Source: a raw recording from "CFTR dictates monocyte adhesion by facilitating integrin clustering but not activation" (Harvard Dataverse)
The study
The authors ask how CFTR, the channel mutated in cystic fibrosis, bears on monocyte adhesion. Monocytes are filmed in a flow chamber, which the paper describes as coated with P-selectin and ICAM-1, on three experiment days, with or without the chemokine CCL2 and with 0, 10 or 50 µM CFTR inhibitor.

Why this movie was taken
It is one of many short fields recorded to compare these conditions; 'Adherence' names the assay, not what each cell does. Here CCL2 is present and cells were treated with 50 µM inhibitor (compound and timing not recorded). Monocyte source is not recorded for this assay; other folders use human blood monocytes. Greyscale is transmitted light with DIC-like relief; nothing is labelled, so integrins cannot be seen. Dark bands at top and bottom appear to be channel walls. Flow runs right to left (inferred from motion); shear stress and time since perfusion began are unknown. No addition during the movie is recorded. 512 x 512 px, about 0.97 µm per pixel (inferred); 30 raw frames 0.1 s apart (inferred), 0 to 2.9 s, fixed contrast, no registration or shading correction. Cell density differs between fields.

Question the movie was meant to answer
Under flow, with CCL2 and CFTR inhibitor, which monocytes stay in place and which move, and how?

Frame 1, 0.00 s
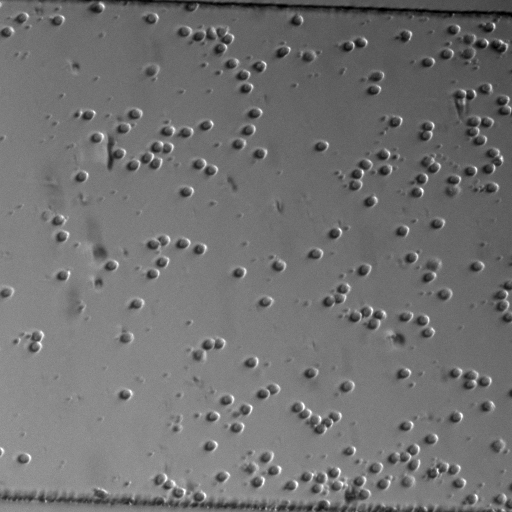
Monocytes, each roughly 12 µm across, are spread over the floor of a flow chamber that imitates inflamed vessel wall. On such surfaces, P-selectin normally catches PSGL-1 on the cell's microvilli. These bonds form and break quickly, so a cell pushed by flow rolls or tethers briefly. CCL2, acting through CCR2, can then signal from inside the cell to β2 integrins such as LFA-1, which extend, grip ICAM-1 and turn rolling into arrest. The experiment asks whether blocking the chloride and bicarbonate channel CFTR shifts that balance; without the matched conditions, this field alone cannot show the inhibitor's effect.

Well over a hundred cells lie between the channel walls, most sharply focused in a common plane, consistent with contact with or closeness to the coated floor. They are compact and round, with no obvious flattening or lamellipodia, so spreading and crawling have not visibly begun. A few blurred cells probably sit slightly higher. Several cells form pairs and short chains, perhaps because captured cells catch others, though chance settling or aggregation could do the same. The much smaller bodies may be platelets or fragments. Round shape fits rolling, early arrest or mere settling alike, so only displacement over the coming frames can separate held cells from moving ones.

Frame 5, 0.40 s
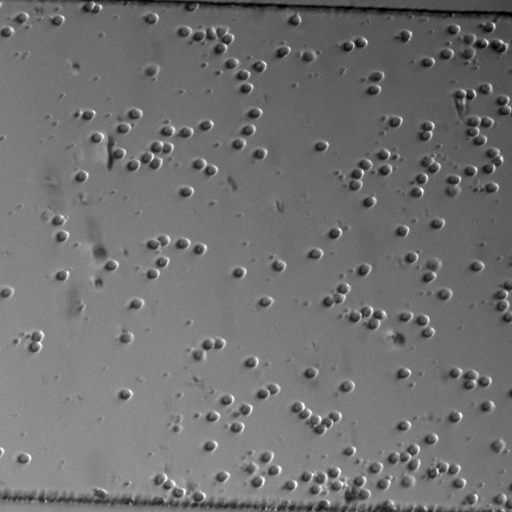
Two monocytes are captured from free flow. At 0.00 s they streak along the lower wall, smeared over about 65 µm; by 0.10 s they lie together roughly 50 µm downstream, and over the next 0.1 s they move only a few micrometres. A speed near 0.5 mm/s has thus been lost within about 0.1 s. P-selectin normally catches cells this quickly, though slower fluid beside the wall probably helps. The pair then turns over and tumbles about 15 µm further by 0.40 s, so capture is not yet arrest.

The rest of the population is mostly held, including nearly all pairs and chains. The wait is too short to prove integrin arrest, since P-selectin–PSGL-1 tethers can also last 0.4 s.

A minority creep downstream. An isolated cell near the upper wall and another in the lower half each advance 2–2.5 µm, roughly 5–6 µm/s, and a third, mid-channel, moves about half as far. The lower cell goes in small steps, which fits rolling, although cell rotation cannot be resolved. The upper-wall cell is drawn into a point toward the wall, probably a membrane anchor under load. Beside that wall, another cell's partner, overlapping it at first, slides out to its downstream side.

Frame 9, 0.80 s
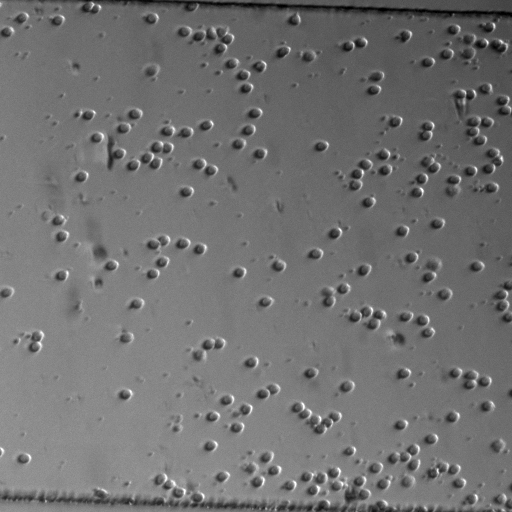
Adhesion fails abruptly in one monocyte while nearly all its neighbours hold. In a three-cell group right of mid-channel, the middle cell stays wedged between the other two through 0.70 s but slips about 1 µm, as if its bonds were already giving way. By 0.80 s it is gone from that spot, and a blurred cell sits about 12 µm away, beside the downstream member. The likeliest reading is that its last tethers broke and flow carried it around its neighbour within 0.1 s. The blur fits movement during the exposure, so lift-off from the floor is not shown, and a passing cell replacing it cannot be fully excluded. Its two partners did not move, so their own attachments to the floor probably hold them, rather than cell–cell contact.

Slow travel continues separately. Two round cells in the lower half each advance nearly 3 µm, about 7 µm/s, in small successive increments. The pair captured at the lower wall brakes strongly, going about 6 µm in 0.4 s. This fits rolling on rapidly exchanging bonds, but whether P-selectin or weakly engaged integrin carries the load is not visible.

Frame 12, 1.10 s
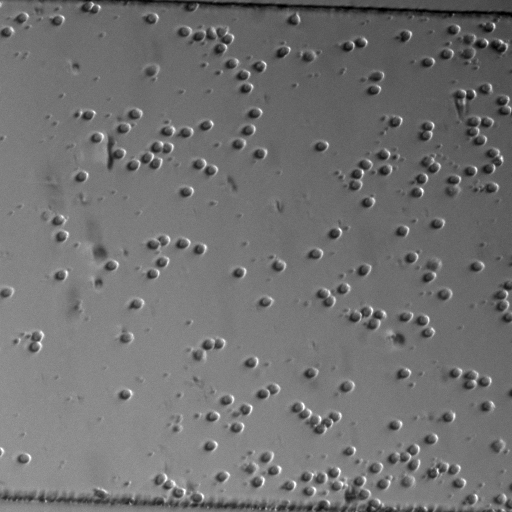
The monocyte that broke loose is caught again within about 0.1 s. By 0.90 s it has come into sharp focus against the downstream member of its old group, having moved roughly 3 µm further, and it then slows to a near stop over the next 0.2 s. It probably stayed close enough to the floor for its microvilli to form new bonds, perhaps helped by shelter or contact from the held neighbour. This supports release followed by recapture, though a different passing cell could still have been captured there.

Rolling continues, and in one lower-half monocyte it quickens: that cell advances about 6 µm in 0.3 s, near 19 µm/s, in steps that lengthen. Another upstream of it covers about 4 µm, more than half of it by 0.90 s, as if a single load-bearing bond had let go. One near the lower wall also covers about 4 µm, while the pair captured at that wall moves about 6 µm and ends close beside a held cell. Bond breakage may be outpacing replacement in the faster cell. Almost all other monocytes hold position, so CCL2-treated cells given inhibitor can still resist this flow for over a second.

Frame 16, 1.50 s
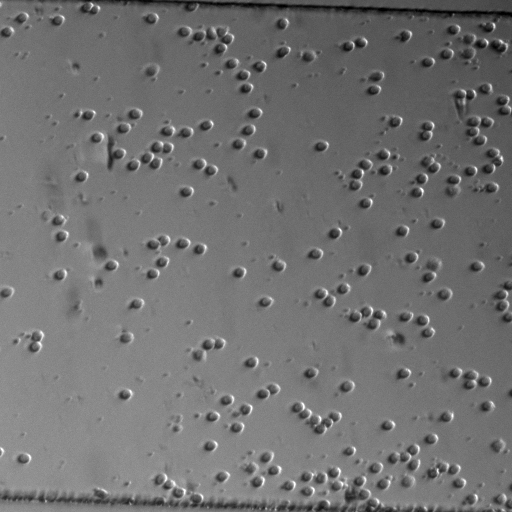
A second monocyte now passes through release and recapture, so loss of adhesion is not necessarily final here. The cell beside the upper wall barely moves until 1.10 s, while still drawn into a point toward the wall. It then loses the point, slips about 8 µm between 1.20 and 1.40 s, and goes less than 2 µm in the next 0.1 s, now round. The point was probably a membrane tether or tail that tore free; neutrophils rolling on P-selectin also jump forward when one tether breaks (PMC4928115). New bonds probably brake it.

The fast lower-half monocyte follows a milder version: two steps of nearly 3 µm, then steps of only about 1 µm. This fits a brief shortage of bonds followed by replacement. The roller upstream of it also slows, to about 4–5 µm/s, and the previously recaptured cell creeps roughly 2 µm past its held neighbour, so its near stop was slow rolling rather than firm arrest. Near the lower wall, two quicker movers brake hard, each covering about 1 µm in 0.4 s. The mid-channel creeper slips about 1 µm near 1.40 s.

Most other monocytes hold, showing that adhesion strength differs between cells exposed to the same treatment.

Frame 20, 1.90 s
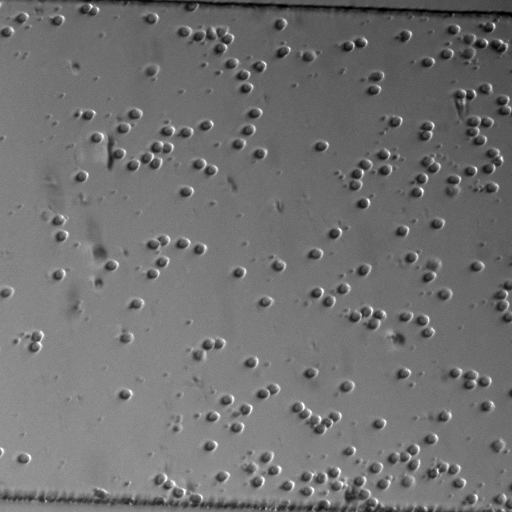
Rolling monocytes keep slipping and being braked while the held majority stays put, so the two behaviours still coexist in neighbouring cells. The fast lower-half monocyte moves only about 1 µm by 1.60 s, then takes two steps of about 3 µm or more, slightly blurred at 1.70 s, and slows to less than 1 µm again by 1.90 s. Having seen it surge and brake twice, I read it as a cell rolling on few bonds: losing one lets flow push it until others form. Chance clustering of bonds or an uneven coating could set this rhythm.

The monocyte recaptured earlier now leaves its held neighbour, advancing 3–4 µm (about 9 µm/s), faster than before and with one longer step of 1.5 µm near 1.80 s. Its neighbour stays still, so contact with that cell did not produce lasting arrest. The upper-wall cell recaptured earlier, the roller upstream of the fast cell and the mid-channel creeper each go about 2 µm. The two cells braked near the lower wall creep well under 1 µm, the nearest thing here to a change from rolling to arrest, though neither is wholly still.

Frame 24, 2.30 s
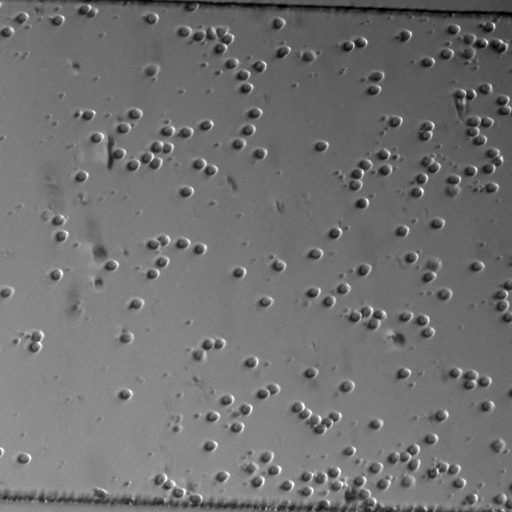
Rolling becomes slower in the monocytes that had been slipping, but it does not become fully steady. The fast lower-half cell advances only about 3 µm in 0.4 s, near 8 µm/s and less than half its previous mean speed. Its first three steps are 0.5–0.7 µm, then the last lengthens to 1.5 µm, so a small slip is beginning again. This irregular timing is expected if only a few bonds carry the load by chance, though a locally denser patch of coating could also slow it.

The roller upstream of it and the monocyte that left its held neighbour each go about 3 µm, and the recaptured upper-wall cell about 2 µm. An isolated mid-channel cell far downstream, slow until now, also quickens, creeping nearly 3 µm with its longest steps around 2.10–2.20 s. These cells are all still moving, so recapture has not yet produced integrin-type arrest.

Nearly all other monocytes, including most pairs and chains, stay fixed and round. None visibly detaches or begins to spread.

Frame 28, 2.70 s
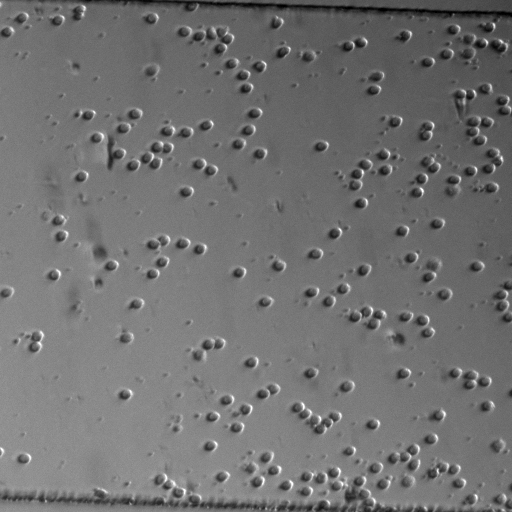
Adhesion in touching monocytes gives way partly rather than completely: a pair beside the upper wall swings from lying along the flow to lying across it, mostly between 2.40 and 2.60 s. The likeliest reading is that the upstream cell slips around its partner, moving about 13 µm while the partner yields 5–6 µm, although the two could have swapped roles. The cells stay together, so floor bonds or cell–cell contact probably act as a pivot while drag turns them, helped by faster flow away from the wall. The swing slows sharply by 2.70 s, too soon to call arrest.

Single rollers remain slow but differ in rhythm. The lower-half cell that had surged takes one more small slip, nearly 2 µm by 2.40 s, and then brakes to steps of 0.2–0.6 µm. The one upstream of it instead advances about 3 µm in even steps (near 7 µm/s), while the far-downstream mid-channel cell and the one that left its neighbour go about 2 µm. Bond turnover is therefore steady in one roller and still intermittent in the other. The majority still holds, with no spreading.

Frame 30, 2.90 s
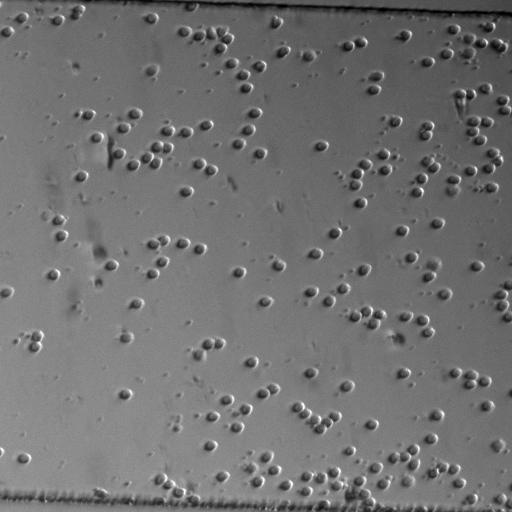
Monocyte adhesion settles into slow creep without new release or capture. The pair beside the upper wall does not resume its swing: its cells stay in contact and advance only about 1–2 µm, the one farther from the wall slightly more. Bonds to the floor have therefore probably braked the turn, but the continuing drift means firm arrest is not shown.

The known rollers now move alike: the lower-half cell that had surged and the one upstream of it each go just over 1 µm (6–7 µm/s). The far-downstream mid-channel cell and the one that left its neighbour creep less than 1 µm, while a cell by the lower wall that had crept at 1–2 µm/s quickens to about 4 µm/s. Rolling speed thus varies over time within a cell, as expected from few, rapidly exchanging bonds.

Nearly all other monocytes hold, still round. So with CCL2 and inhibitor most resist this flow for 2.9 s, while a minority roll or slip. Whether integrins or selectin tethers hold them, and what CFTR inhibition changes, needs longer recordings and the matched conditions.

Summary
On P-selectin and ICAM-1 under flow, a monocyte's fate depends on how many bonds it holds. Brief P-selectin–PSGL-1 bonds permit rolling, while CCL2-activated β2 integrins can hold the cell still; no molecule is visible here.

From 0 to 2.9 s most of well over a hundred monocytes stayed put and round, without visible spreading. About a dozen moved downstream, mostly in small steps at 2–7 µm/s, as expected if bonds break and re-form. Two monocytes were caught from free flow at the lower wall by 0.10 s, tumbled on and nearly stopped by about 1.1 s. One lower-half cell averaged about 12 µm/s, surging near 0.9–1.3 s, again at 1.6–1.8 s and weakly at 2.2–2.4 s, braking each time. A cell wedged in a three-cell group apparently broke free between 0.70 and 0.80 s and was caught by 0.90 s. A cell at the upper wall, drawn into a point toward the wall, lost that point and slipped at 1.20–1.40 s, then was braked. A touching pair pivoted at 2.40–2.60 s. Individual monocytes therefore gained and lost adhesion within tenths of a second, while their neighbours held.

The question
The movie answers this partly. It clearly shows which monocytes stay and which move: comparing 0.00 with 2.90 s, nearly all isolated cells, pairs and chains hold, while about a dozen shift by roughly 4–34 µm. The intermediate frames show how: slow, rolling-like creep (the roller upstream of the fast cell), surges with braking (the fast cell, 0.80–2.40 s), capture from flow (0.00–0.40 s), probable release and recapture (0.70–0.90 and 1.20–1.40 s), and pair pivoting (2.30–2.90 s).

It does not show cell rotation, so rolling is inferred. Holding for 2.9 s does not prove integrin arrest. CFTR inhibition cannot be credited with either behaviour. In single fields from the same day, under a tenth of cells moved more than 2 µm both here and with CCL2 alone, about half without CCL2 or inhibitor, but over 40% in another field of this same treatment. Fields of one treatment thus differ too much for one to stand for it. In related work, CFTR-deficient monocytes cluster integrins poorly although activation is normal, and adhere less (PMC13685610).

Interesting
1. *Monocytes near the lower wall almost stop.* One single cell moves about 8 µm by 1.50 s, then less than 2 µm. The pair captured from flow brakes by about 1.1 s beside a held cell, and the member that stays trackable then creeps about 3 µm. The slowing is sure; contact or the slow near-wall fluid could explain the pair, and integrin involvement is a guess. Test: record for minutes with LFA-1 and Mac-1 blocking antibodies, and image an activation-specific β2 antibody.

2. *A drawn-out point is lost just before one monocyte slips.* It could be a load-bearing tether or tail; broken tethers make rolling neutrophils jump (PMC4928115). The order is fairly sure, the structure uncertain. A point could equally retract because the cell moved. Test: film membrane-labelled cells at 500 frames/s or more, with and without PSGL-1 blockade; this would also show whether released cells are truly recaptured within 0.1 s.

3. *A touching pair turns across the flow without separating.* Cell–cell adhesion could let one held monocyte retain another. The swing is fairly sure, its cause uncertain; the nearby wall may contribute. Test: track labelled pairs away from walls while blocking L-selectin or PSGL-1 on the cells, with floor capture controlled separately.

